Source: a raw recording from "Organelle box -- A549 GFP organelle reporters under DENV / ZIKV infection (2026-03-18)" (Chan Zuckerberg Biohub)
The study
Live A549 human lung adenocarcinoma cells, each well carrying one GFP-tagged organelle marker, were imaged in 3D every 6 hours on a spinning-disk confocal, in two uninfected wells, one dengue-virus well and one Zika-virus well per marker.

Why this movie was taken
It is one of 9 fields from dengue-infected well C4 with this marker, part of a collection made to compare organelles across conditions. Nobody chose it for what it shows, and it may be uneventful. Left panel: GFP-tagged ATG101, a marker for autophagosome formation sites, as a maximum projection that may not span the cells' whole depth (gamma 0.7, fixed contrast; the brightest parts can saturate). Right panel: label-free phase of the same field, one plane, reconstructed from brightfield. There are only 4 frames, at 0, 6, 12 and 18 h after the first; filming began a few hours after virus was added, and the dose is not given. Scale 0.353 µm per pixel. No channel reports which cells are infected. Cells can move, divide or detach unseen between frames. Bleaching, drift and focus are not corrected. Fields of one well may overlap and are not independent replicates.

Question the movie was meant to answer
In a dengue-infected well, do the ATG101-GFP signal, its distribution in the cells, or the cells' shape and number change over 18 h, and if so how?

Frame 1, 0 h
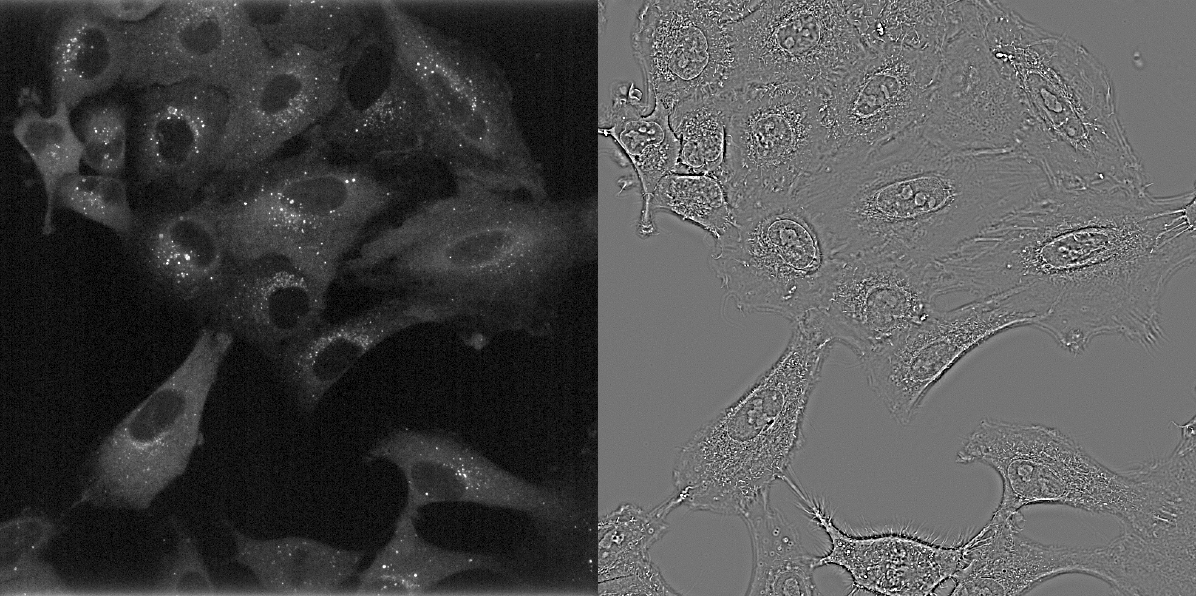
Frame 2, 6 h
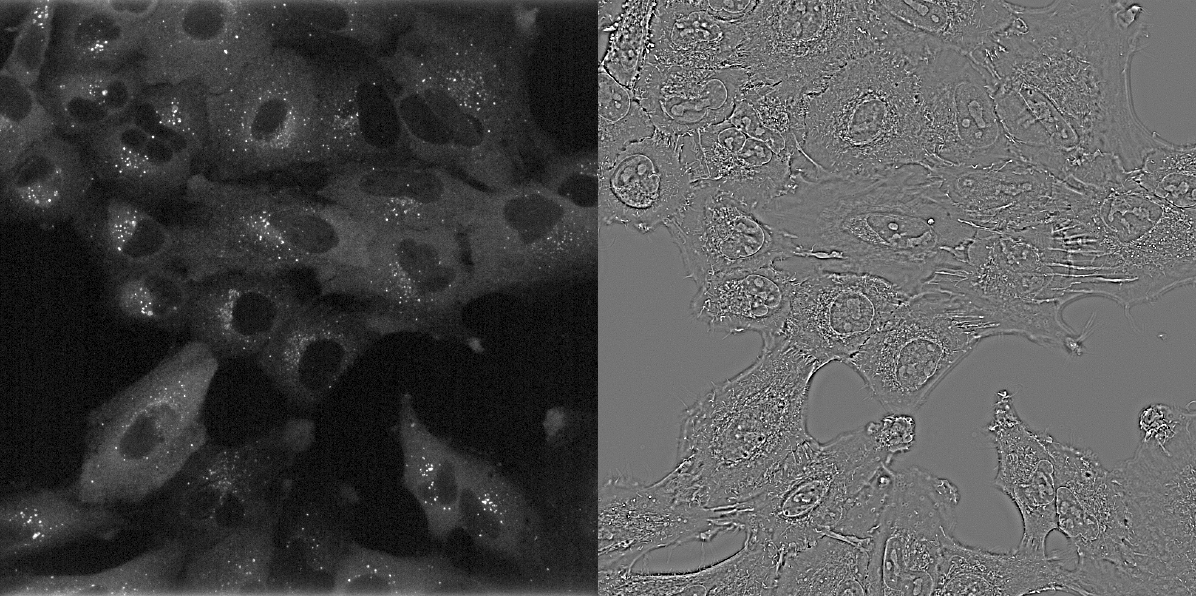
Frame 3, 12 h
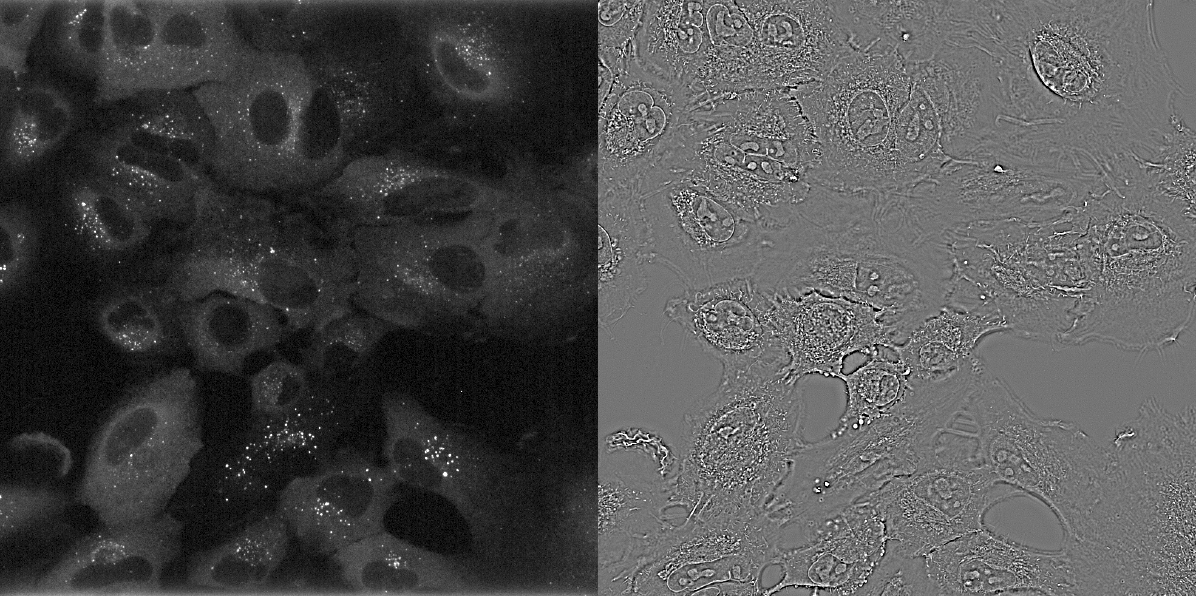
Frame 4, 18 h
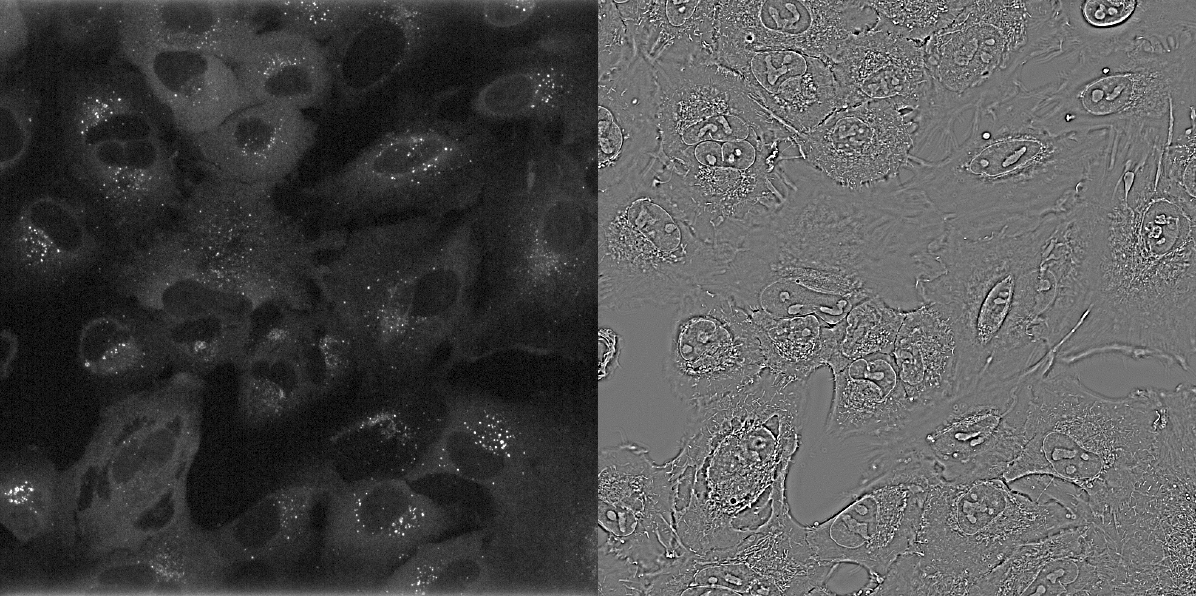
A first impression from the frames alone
Sharply bordered ATG101-poor areas surround the nucleus as the cell spreads. At 12 h this cell's ATG101-GFP is almost uniform outside the nucleus. By 18 h several angular areas flank the nucleus, the largest about 15 by 8 µm, with about a third of the cytoplasmic signal. In phase, the nucleus and a compact granular zone have a strong outline, and the areas outside are smooth. The cell has also spread and dimmed, so thinning or tearing of a stretched cell, with organelles drawn inward, fits best. Swollen ER or large vacuoles, possibly virus-related, are less likely. A second cell lying on this one, or a cell-in-cell arrangement, could also leave crescent-shaped gaps around an oval body, but only one nucleus is evident. The notes mention similar areas in a stretched cell in another field of this well, so it may recur, though two cells cannot tie it to infection.

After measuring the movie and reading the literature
Sharp windows beside the nucleus of spread cells
In two clear cells from one dengue well, and one doubtful cell from a Zika well, sharply outlined areas with little cytoplasmic signal appeared around a dense central body by 18 hours; none was seen in two uninfected fields, too few to link it to infection.

No test of cause was possible: there is no infection marker, 3D stack, membrane dye or frame between 12 and 18 h, and only two uninfected fields were examined. What follows is mainly a description of two clear cells and one doubtful one.

By 18 h, one spread cell in this dengue well shows several sharply edged areas beside its nucleus that have lost most cytoplasmic GFP. They were absent at 12 h, and the larger ones match outlines in the phase panel. The largest is 15.1 by 7.5 µm and keeps about 28% of nearby cytoplasmic signal after background removal. Nucleus and granular cytoplasm form a compact central body; the outer rim stays in place. A maximum projection cannot create a dark area, although cytoplasm outside the captured depth could be missed.

The cell was larger at 18 h than at 12 h (2153 against 1656 µm2) with equal summed GFP, so spreading could explain its dimming. That measure is noisy: summed GFP was about 26% higher at 6 h, and the fraction of low-signal area was 12.7% at 0 h, against 6.9% at 18 h.

A second clear cell is in DENV_2, from the same well: continuous at 12 h, with long strand-crossed windows around a compact body at 18 h. In ZIKV_2, smaller windows surround a cell body at 18 h, but crowding makes gaps between cells about as likely. None was seen in DENV_4 or two uninfected fields. Thus 3 of 4 infected and 0 of 2 uninfected fields, or 2 of 4 without the doubtful cell: neither is significant. The partly blind crops included only three uninfected 18 h crops.

The best reading is that cytoplasm thinned or drew inward while the edge stayed attached. Excess signal over a crude empty-hole prediction (8.6-9.1 against 3.2) favours a thin remaining layer, but the model fits poorly and two of nine regions went the other way. ER-derived vacuoles or an overlapping cell remain possible, and ordinary mechanical thinning without virus fits equally well.

The record has no paper. The nearest paper opened, PMC10766649, reports perinuclear gathering of cytoskeleton in Zika infection; PMC10754076 reports gathering of ER; vacuolization is reported after Zika. Only the windowed appearance was not found, in a short search that could not open the main vacuolization paper. The archive's 3D stacks and blind scoring of all 17 uninfected fields would settle most of this.

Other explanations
(a) Large membrane-bound vacuoles or dilated ER (about 20%): for, continuous outlines and septum-like partitions in DENV_2, and known Zika vacuolization; against, angular shape, and in a maximum projection a vacuole must span nearly the captured depth to look this dark. Not excluded. (b) A second cell above or below, or gaps between cells (about 20% overall; about even for ZIKV_2): against in the main and DENV_2 cells, one nucleus per rim and GFP continuity; not tested in 3D. (c) Purely mechanical thinning or tearing of a spread cell without any role of virus: overlaps the main explanation and is fully compatible with the data; well-spread uninfected cells without windows exist but spread area was not matched. (d) Nuclear lobes: mimic in GFP (DENV_4) but show nucleoli in phase, which these areas lack. (e) Display, bleaching, saturation or projection artefact: unlikely, as two separate channels agree.

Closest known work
Nearest opened: PMC10766649 (selected passages): Zika relocates F-actin, tubulin and vimentin to the perinuclear region, with a tubulin cage; A549 is among its cells. Same: perinuclear gathering. Differs: fixed cells, no windows in passages read. PMC10754076 (selected passages): flaviviruses gather host ER in perinuclear compartments of 50-300 µm2; differs, ER markers, no windows in passages read. PMC9555206 (selected passages): vacuoles and paraptosis-like death in Zika-infected neural progenitors; it cites Monel 2017 (PMC5470047, tried, not available) for massive vacuolization in HeLa, fibroblasts and astrocytes. PMC7508361 (selected passages): vacuolization in Zika-infected myoblasts at 48 h. PMC5490010 and PMC10959525 (not opened, search abstracts): openings through spread endothelial cells after bacterial toxins. Left as new: only the appearance of strand-crossed windows around a compact body in 2 clear cells.

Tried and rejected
A fixed-level threshold missed the areas. A fill-depth detector found two in the main cell at 18 h but gave 522 regions, mostly nuclei and gaps, so its counts are not used. Of 60 shuffled, unlabelled crops I called 8 as windows; all 8 were 18 h crops from main, DENV_2 and ZIKV_2, and are only 3 cells. Weak evidence: I had seen these cells before, only 12 of 60 crops were uninfected and only 3 of those were from 18 h; DENV_4 contributed no 18 h crop, so its negative, like much of the controls', rests on viewing whole frames. Eight crops stayed doubtful, all from infected fields before 18 h; they were not counted. Four listed movies were not opened (limit of five). Cells were not counted or matched for spread area, so no rate per cell is given.

